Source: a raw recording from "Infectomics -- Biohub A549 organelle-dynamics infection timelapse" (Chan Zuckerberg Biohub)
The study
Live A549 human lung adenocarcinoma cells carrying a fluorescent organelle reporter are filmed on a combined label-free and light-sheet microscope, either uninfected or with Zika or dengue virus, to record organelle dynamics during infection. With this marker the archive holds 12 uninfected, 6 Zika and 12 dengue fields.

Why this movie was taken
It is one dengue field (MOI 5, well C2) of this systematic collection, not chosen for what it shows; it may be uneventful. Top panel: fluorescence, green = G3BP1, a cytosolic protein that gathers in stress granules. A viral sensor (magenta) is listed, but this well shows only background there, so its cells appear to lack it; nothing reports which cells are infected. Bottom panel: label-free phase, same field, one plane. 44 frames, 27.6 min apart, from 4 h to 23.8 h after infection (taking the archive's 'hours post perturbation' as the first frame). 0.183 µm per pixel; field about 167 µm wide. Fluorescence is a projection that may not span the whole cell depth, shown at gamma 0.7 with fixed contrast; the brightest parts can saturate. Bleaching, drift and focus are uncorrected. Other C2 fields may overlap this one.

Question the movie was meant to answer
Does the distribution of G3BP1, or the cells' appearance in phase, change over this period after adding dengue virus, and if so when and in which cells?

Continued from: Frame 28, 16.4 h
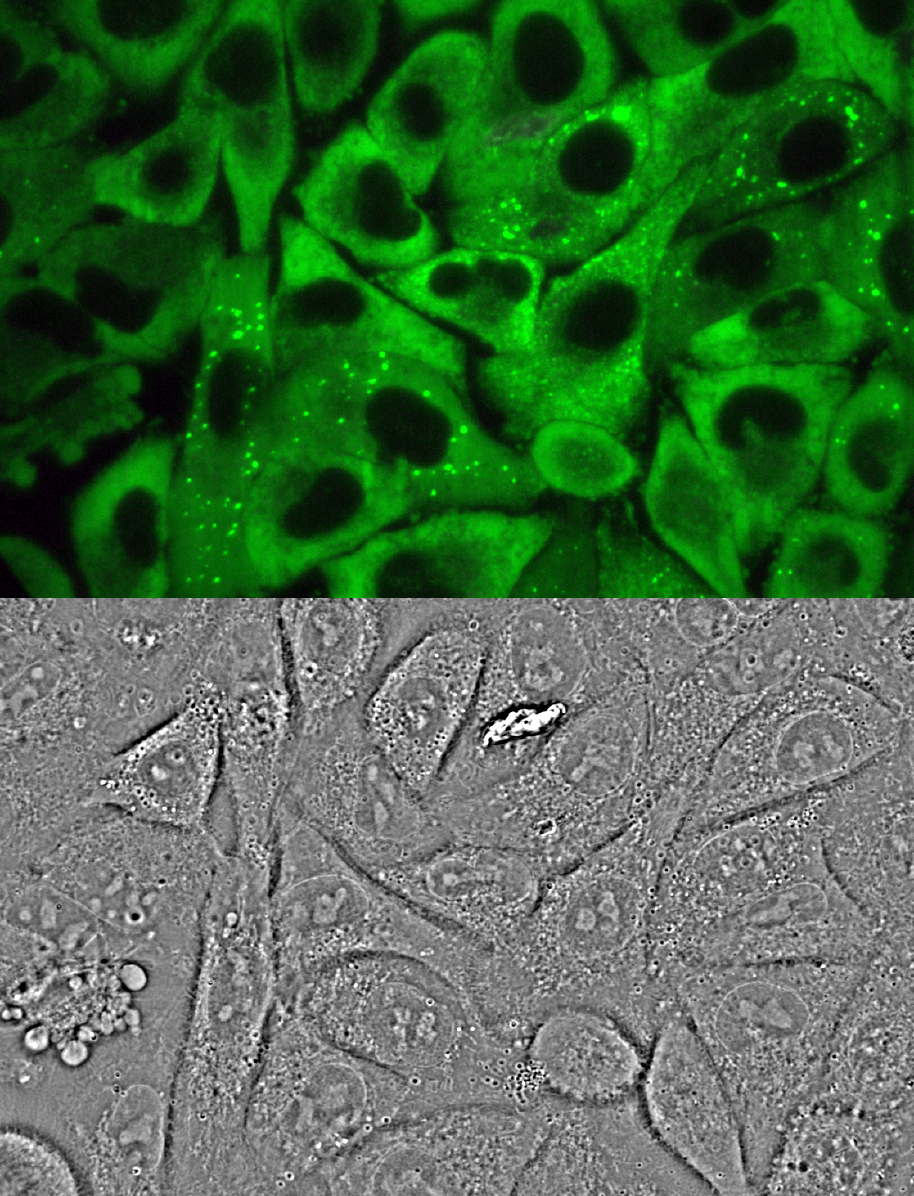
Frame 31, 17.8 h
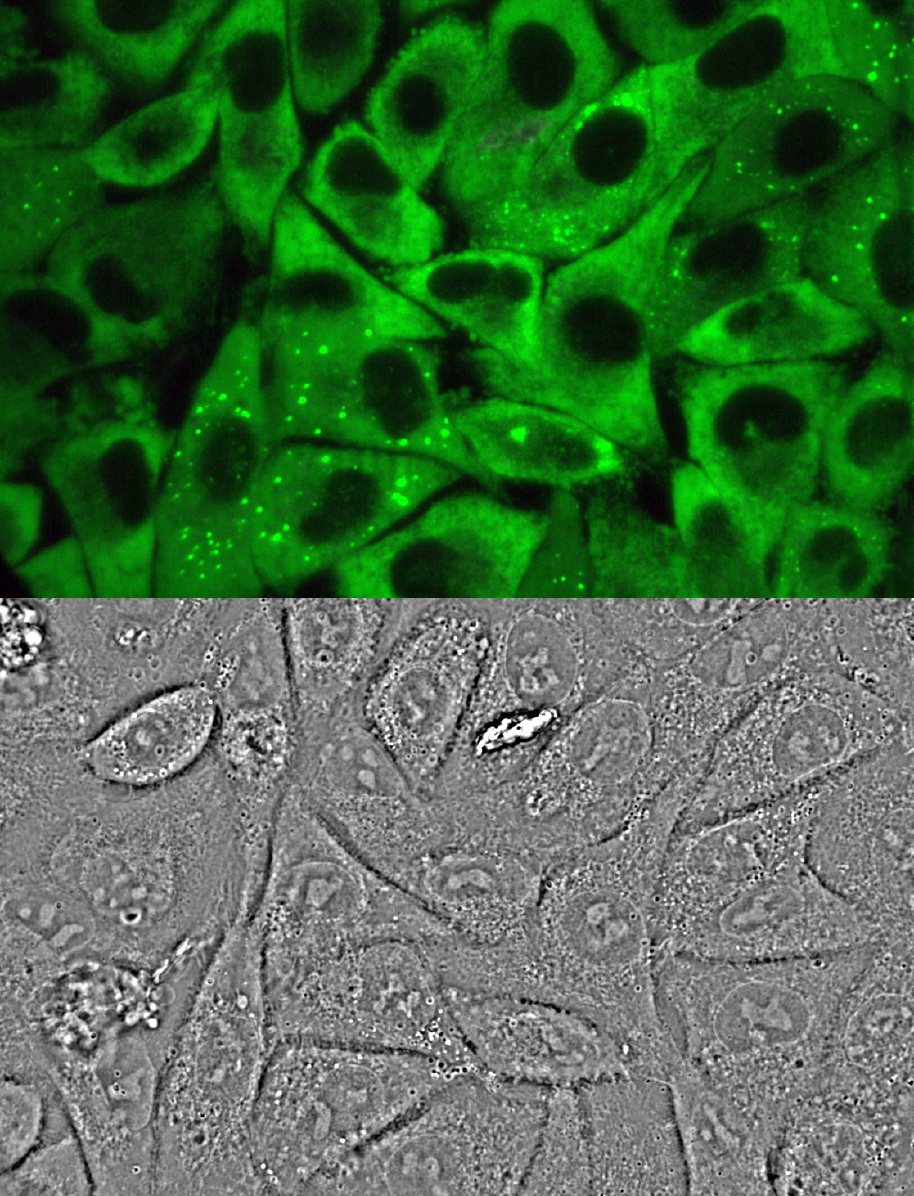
G3BP1 condensation is now turning over in both directions. The flat cell beneath the lower central responder is smooth at 16.4 h, shows faint puncta at 16.9 h and clear foci by 17.4 h. By 17.8 h these are larger in a dimmer cytosol, fitting granule growth as translation stalls. The cell at the upper right corner also gains puncta by 17.4 h, and one daughter of the oval mitotic cell forms a single bright clump over its nuclear area, clear by 17.4 h. Conversely, the tapering central cell loses its fine puncta by 16.9 h and stays smooth, so its block lasted under about 1.5 h, whereas the long left and lower central cells keep granules for about 3 h and the third responder for over 5 h. Infection stage or stress sensitivity could explain this spread; infection is unmarked.

The blebbed left cell stays collapsed, and its G3BP1 fades sharply by 17.8 h, supporting death with probable leakage, although lifting from focus could contribute. Another blebbed body appears at the upper left corner by 17.4 h, its origin unclear.

Division continues: the rounded lower-left cell becomes two bodies by 16.9 h that respread.

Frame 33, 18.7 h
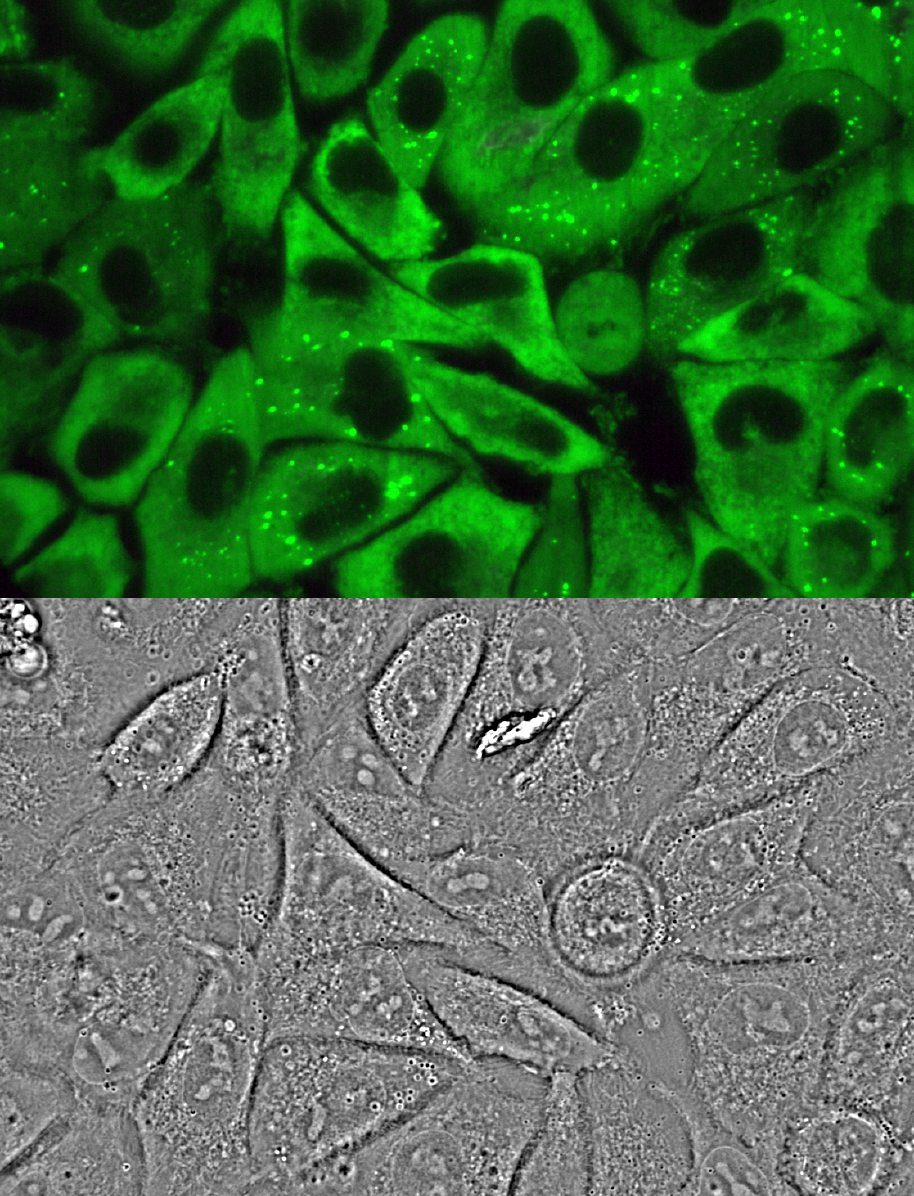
G3BP1 condensation is still spreading, but older responders are also switching off. The knobbly-margined cell left of the refractile debris is smooth at 17.8 h, carries puncta by 18.3 h and holds bright foci by 18.7 h as its margin smooths. The small cell near the right edge follows the same course. A further upper-right cell, just above the flat one that already holds granules, gains foci, and the dim left cell shows fine puncta. Beneath the debris, many fine puncta become fewer, larger foci, fitting granule fusion. Conversely, the right-edge responder is smooth and brighter by 18.7 h, and the long left cell's foci fade, so even blocks lasting several hours can reverse. PKR sensing of dengue RNA remains only one possible cause.

The central cell, probably the tapering one that recently lost its puncta, retracts its margins by 18.3 h and is a sphere by 18.7 h. G3BP1 fills its former nuclear area except for a small central patch, probably condensed chromosomes, suggesting mitosis.

The collapsed left cell is gone by 18.3 h, probably detached, and its neighbour broadens into the vacated space.

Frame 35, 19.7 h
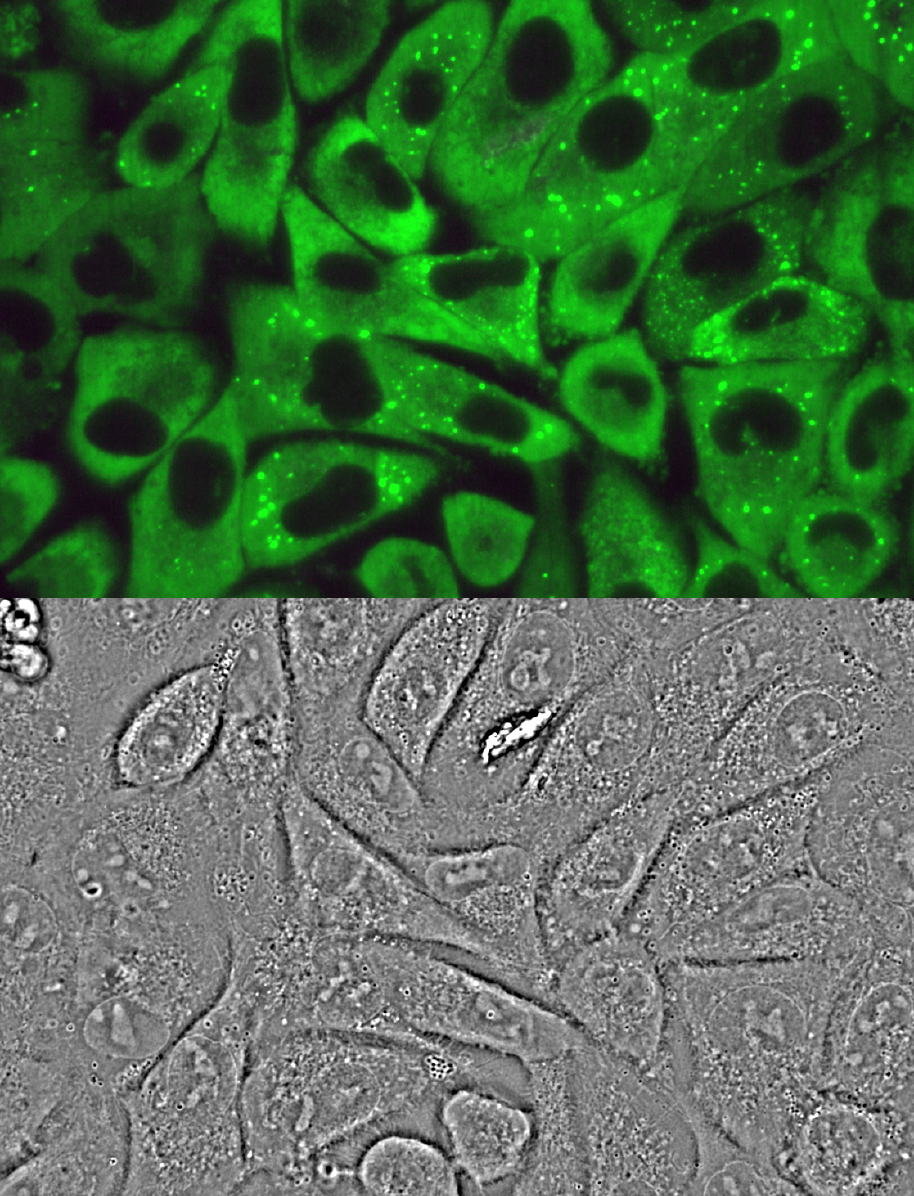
G3BP1 condensation switches on in another cluster of cells. The large cell beneath the lens-shaped one switches first, holding foci by 19.2 h. The central spindle, the polygonal cell just above it and the lens-shaped cell to the right stay essentially smooth at 19.2 h, but carry many foci by 19.7 h, when the compact cell at upper left regains puncta too. Such rapid assembly fits a shared rise in translation-blocking stress, but adjacent smooth cells argue against a uniform response. PKR sensing of dengue RNA remains possible; uninfected fields imaged the same way stay almost granule-free at this time, so light and culture stress alone are unlikely.

Switching off continues too: the small right-edge responder loses most foci, and the dim left cell becomes smooth, consistent with granule dissolution, although focus may contribute there.

The central sphere was mitotic: two daughters are separate by 19.2 h and respread with G3BP1-excluding nuclei by 19.7 h. The smooth cell at the lower edge rounds up by 19.2 h and is two bodies by 19.7 h. Neither pair shows clear granules, so division still proceeds amid widespread condensation.

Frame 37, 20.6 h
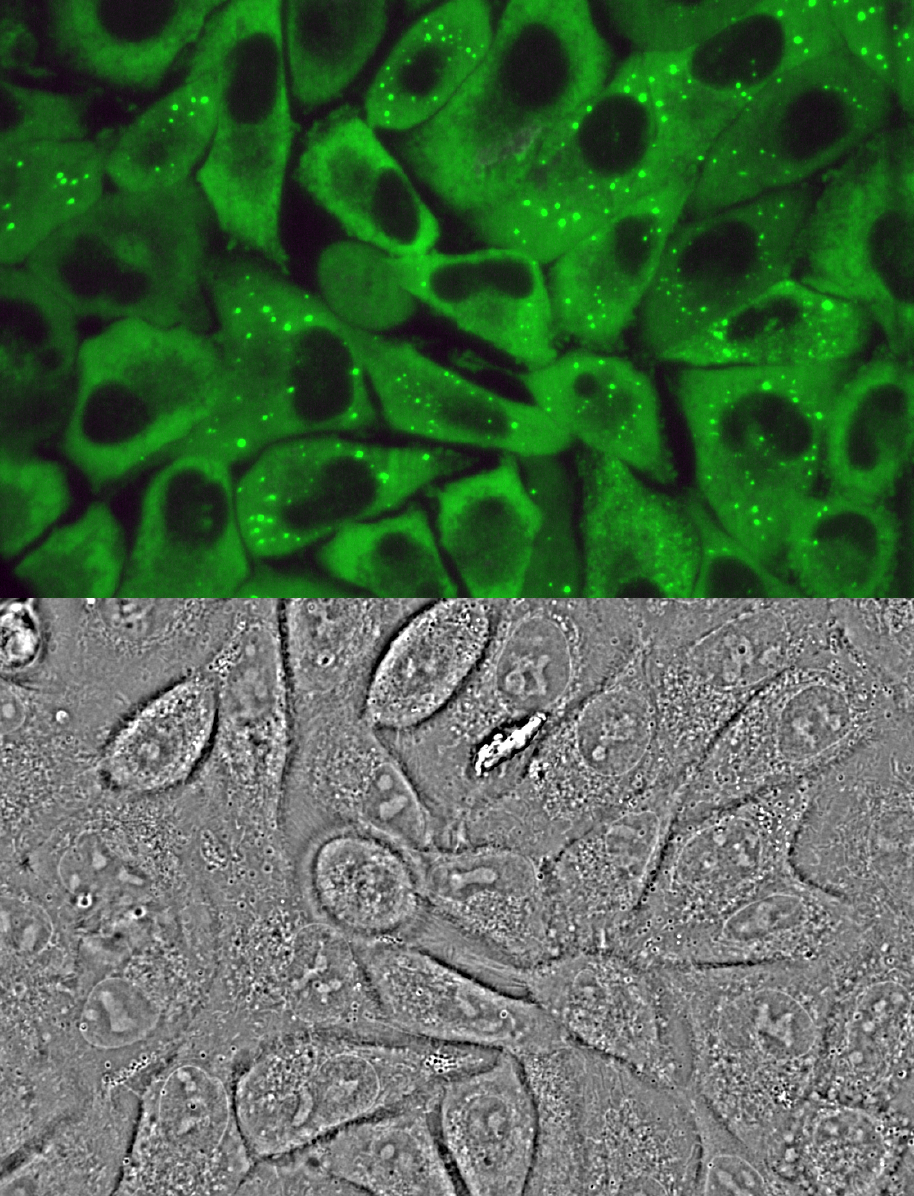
G3BP1 condensation continues to switch on and off cell by cell. The two daughters of the recent central mitosis, now neighbours right of centre, are smooth at 19.7 h, show faint puncta by 20.1 h and hold distinct foci by 20.6 h, so they enter a stress response within about an hour and a half of dividing. The polygonal cell beside them loses almost all its foci over the same hour, so its block was brief. The lower-right compact cell also becomes nearly smooth. In the flat cell beneath the lower central responder, which switched on at about 17 h, a large clump at 20.1 h is replaced by separate smaller foci, fitting granule clustering and partial dissolution, although focus may contribute.

The triangular cell left of centre probably enters mitosis: G3BP1 fills its former nuclear area by 20.1 h, and it rounds to a sphere about 15–18 µm across by 20.6 h, without granules and leaving retraction fibres behind. The lower-edge daughters respread, with nuclei increasingly excluding G3BP1. Cycling persists alongside stress; infection remains unmarked.

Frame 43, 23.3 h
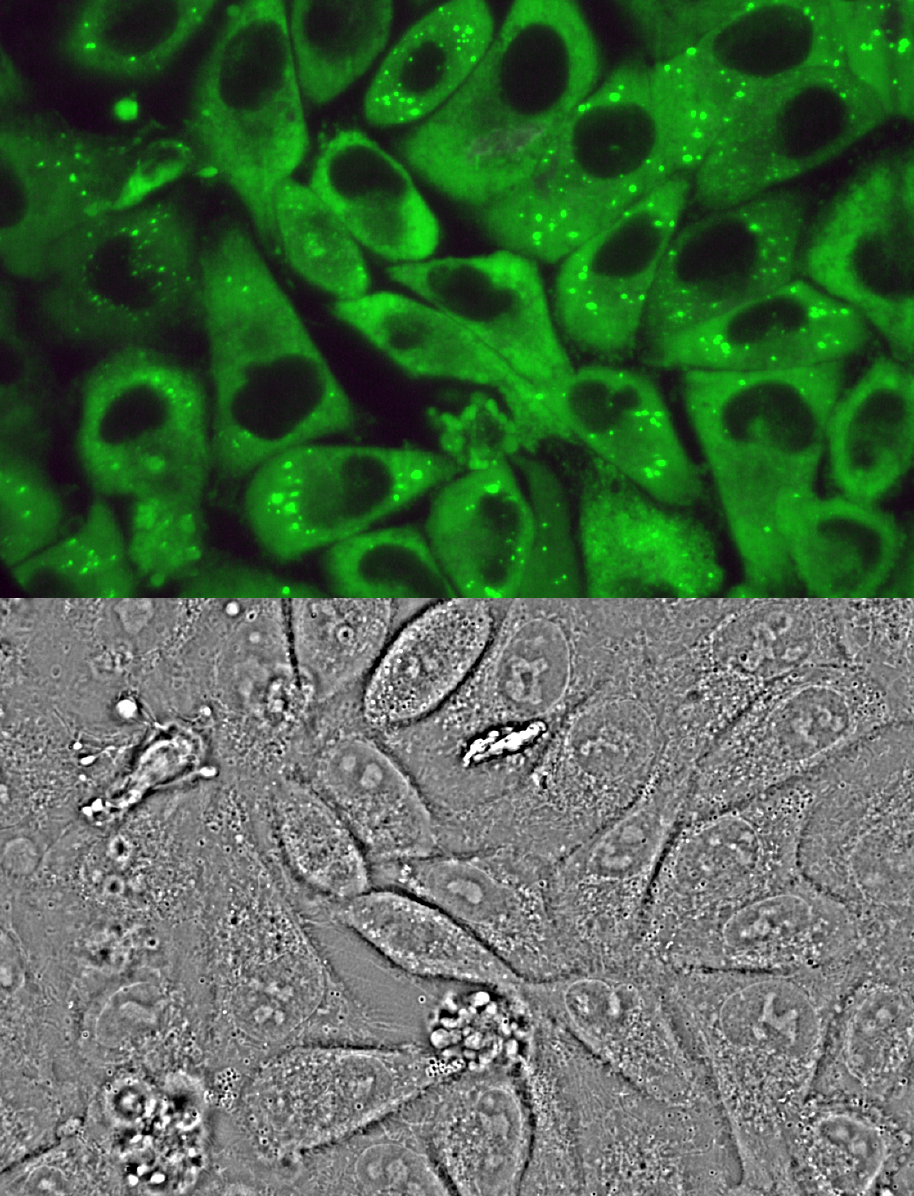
Cell death now joins the granule cycling, with three cells collapsing in about two hours. The lower-left cell becomes a cluster of blebs by 21.5 h and the compact upper-left responder by 22.0 h, later shrinking. The central spindle follows between 22.9 and 23.3 h, leaving a gap in the epithelium. Unlike the earlier reversible blebbing, none recovers here, which fits apoptosis. All three had condensed G3BP1 before. The lower-left cell is the long left responder, whose granules lasted from 15.1 to about 19.2 h; the spindle lost its foci by about 22.4 h, and the compact cell still held foci at 21.5 h. Collapse therefore follows an episode but need not coincide with one. Uninfected fields imaged the same way show no such collapses, so dengue-driven apoptosis is plausible, though infection is unmarked.

G3BP1 condensation still switches both ways: both lower-edge daughters gain foci by 21.5 h and the dim left cell regains them by 22.0–22.4 h, whereas the large triangular cell, the original lower central responder, loses nearly all of its foci.

The rounded cell was mitotic: its two daughters are separate by 21.0 h and then elongate without large granules.

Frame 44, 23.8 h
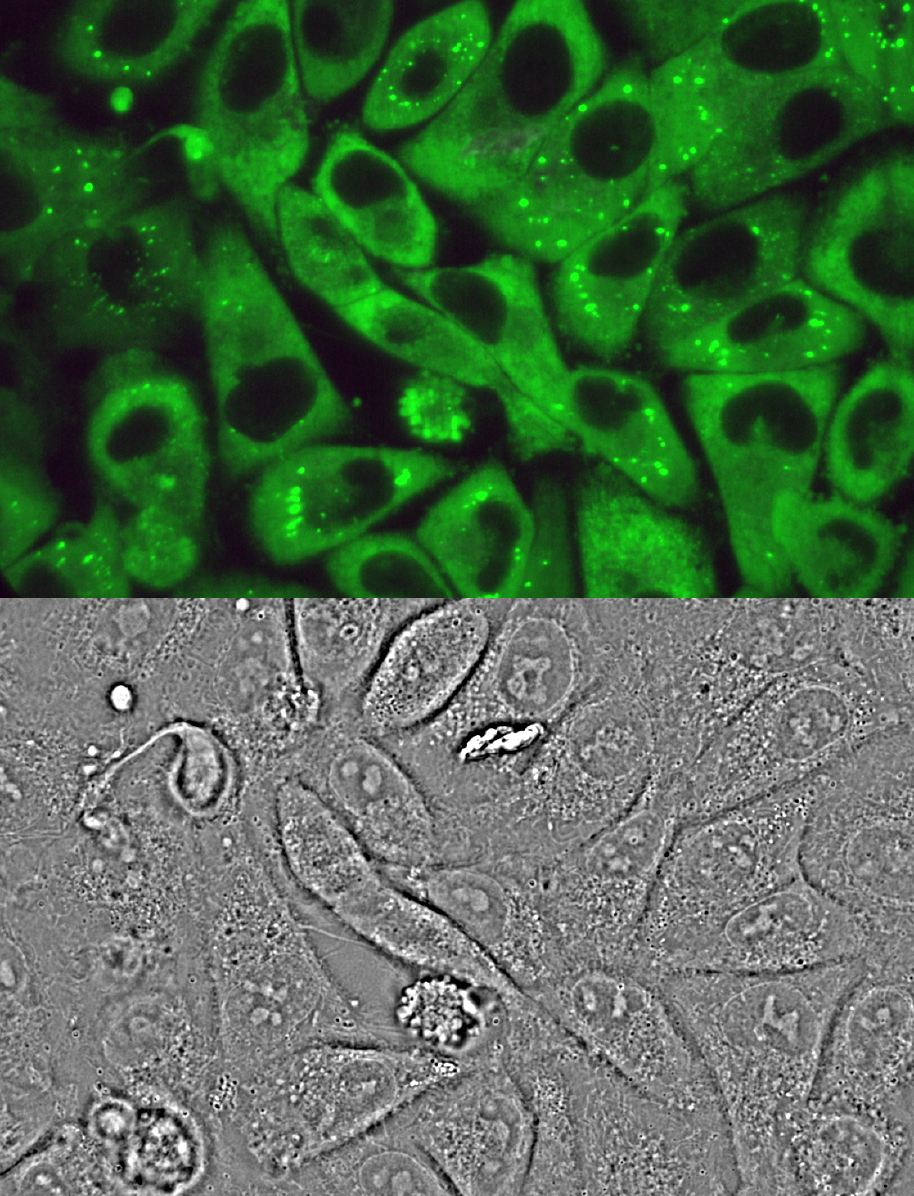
G3BP1 condensation ends the movie in a mixed state: many cells still hold granules and others remain smooth, with no clear new switch in this interval. In the flat lower cell that switched on at about 17 h, foci gather into a short row of large ones, fitting granule fusion while its translation block persists for nearly 7 h. The third responder has now kept granules for more than 11 h.

Dying cells progress instead. The collapsed central spindle draws its ragged remains into a compact, blebbed ball and shifts about 7 µm, fitting loss of adhesion; it keeps bright G3BP1, so it has not grossly leaked. The lower-left corpse replaces its bleb cluster with a rounder mass and a smooth balloon, suggesting late swelling. The upper-left remnant becomes a teardrop on a long tether; whether it is alive is unclear.

Overall, condensation was isolated and brief from 6.3 to 10.0 h, more sustained from 12.3 h and common after 14.6 h, and deaths clustered after 21 h. Three uninfected fields from one well, imaged the same way, stay almost granule-free, apart from one rounded cell that condenses G3BP1 at the very end. Dengue is therefore a likely cause, but no label links it to individual cells.

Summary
G3BP1 is diffuse in the cytosol while mRNAs are being translated. When translation stalls, it condenses with the released mRNAs into stress granules, which dissolve as translation recovers. Translation itself was not measured here.

All cells were smooth at 4.0 h. One flat cell formed granules at 6.3 h and cleared them by 8.1 h; a lower-edge cell did so from 8.6 to 10.0 h. From 12.3 h responses began to overlap, and four more cells switched on between 14.1 and 15.1 h. Condensation then remained common, with cells switching both ways. Episodes lasted from about an hour to more than eleven: the responder that switched on at 12.3 h still held granules at 23.8 h. In several cells puncta became fewer and larger while diffuse G3BP1 dimmed, which fits fusion and recruitment from the cytosol.

Cells kept migrating, and divisions continued until about 21 h. One cell collapsed at 16.4 h, and three more between 21.5 and 23.3 h, probably by apoptosis, although one upper-left remnant remains uncertain.

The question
G3BP1 distribution does change, so the movie answers the descriptive question clearly. Granules are absent at 4.0 h, confined to one visible cell at 9.1 h, clear in two cells at 13.2 h, and present in many at 17.8 and 23.8 h. Responders are scattered, including a flat cell at right and one near the lower left edge at 13.2 h, then lower central, left and upper-right cells at 17.8 h. Phase shows no consistent change matching condensation, mainly motility, division and late collapse.

Dengue is a likely cause. Sharp foci rise about fourfold between 12.7 and 16.4 h, and a second field of the same well rises over similar hours, whereas three uninfected fields from one well stay flat, with only one rounded cell condensing at the end and no collapses seen. Light and culture stress alone are therefore unlikely. In other work with dengue-infected A549 cells, PKR-dependent eIF2α phosphorylation appears after 12 h and peaks at 24 h (PMC10653888), which fits; in Huh7 cells, however, dengue suppressed granules (PMC5225315). No label here shows which cells are infected, and PKR was not tested.

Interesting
1. Stress granules cycle asynchronously. Neighbours differ, and a dim left cell lost its foci by 19.7 h and regained them by 22.4 h; the isolated compact cell condensed at 13.7 h, cleared, and condensed again at 19.7 h. Feedback through eIF2α and GADD34 could drive this. Switching is well supported, and the compact cell's repeat is clear. Test with a translation reporter, PKR loss, and more uninfected wells under the same light.

2. Mitotic cells lacked clear granules, yet some daughters formed them early: puncta by 16.4 h at lower right, foci by 20.6 h in both daughters of the earlier tapering responder, and foci by 21.5 h in both lower-edge daughters. Mitosis may suppress assembly, or daughters may inherit stress. Confidence is moderate for the absence, low for inheritance. Test with lineage tracking, arsenite on synchronised cells, and full-depth imaging.

3. All four collapsing cells had held granules earlier, and three had cleared them about one to two hours before collapse; only the compact cell still held some. Other responders kept granules for many hours and survived. Granules might delay apoptosis, or death may simply follow advanced infection. Confidence is low with so few deaths. Test with a caspase reporter, dengue RNA staining and G3BP1/2 knockout.

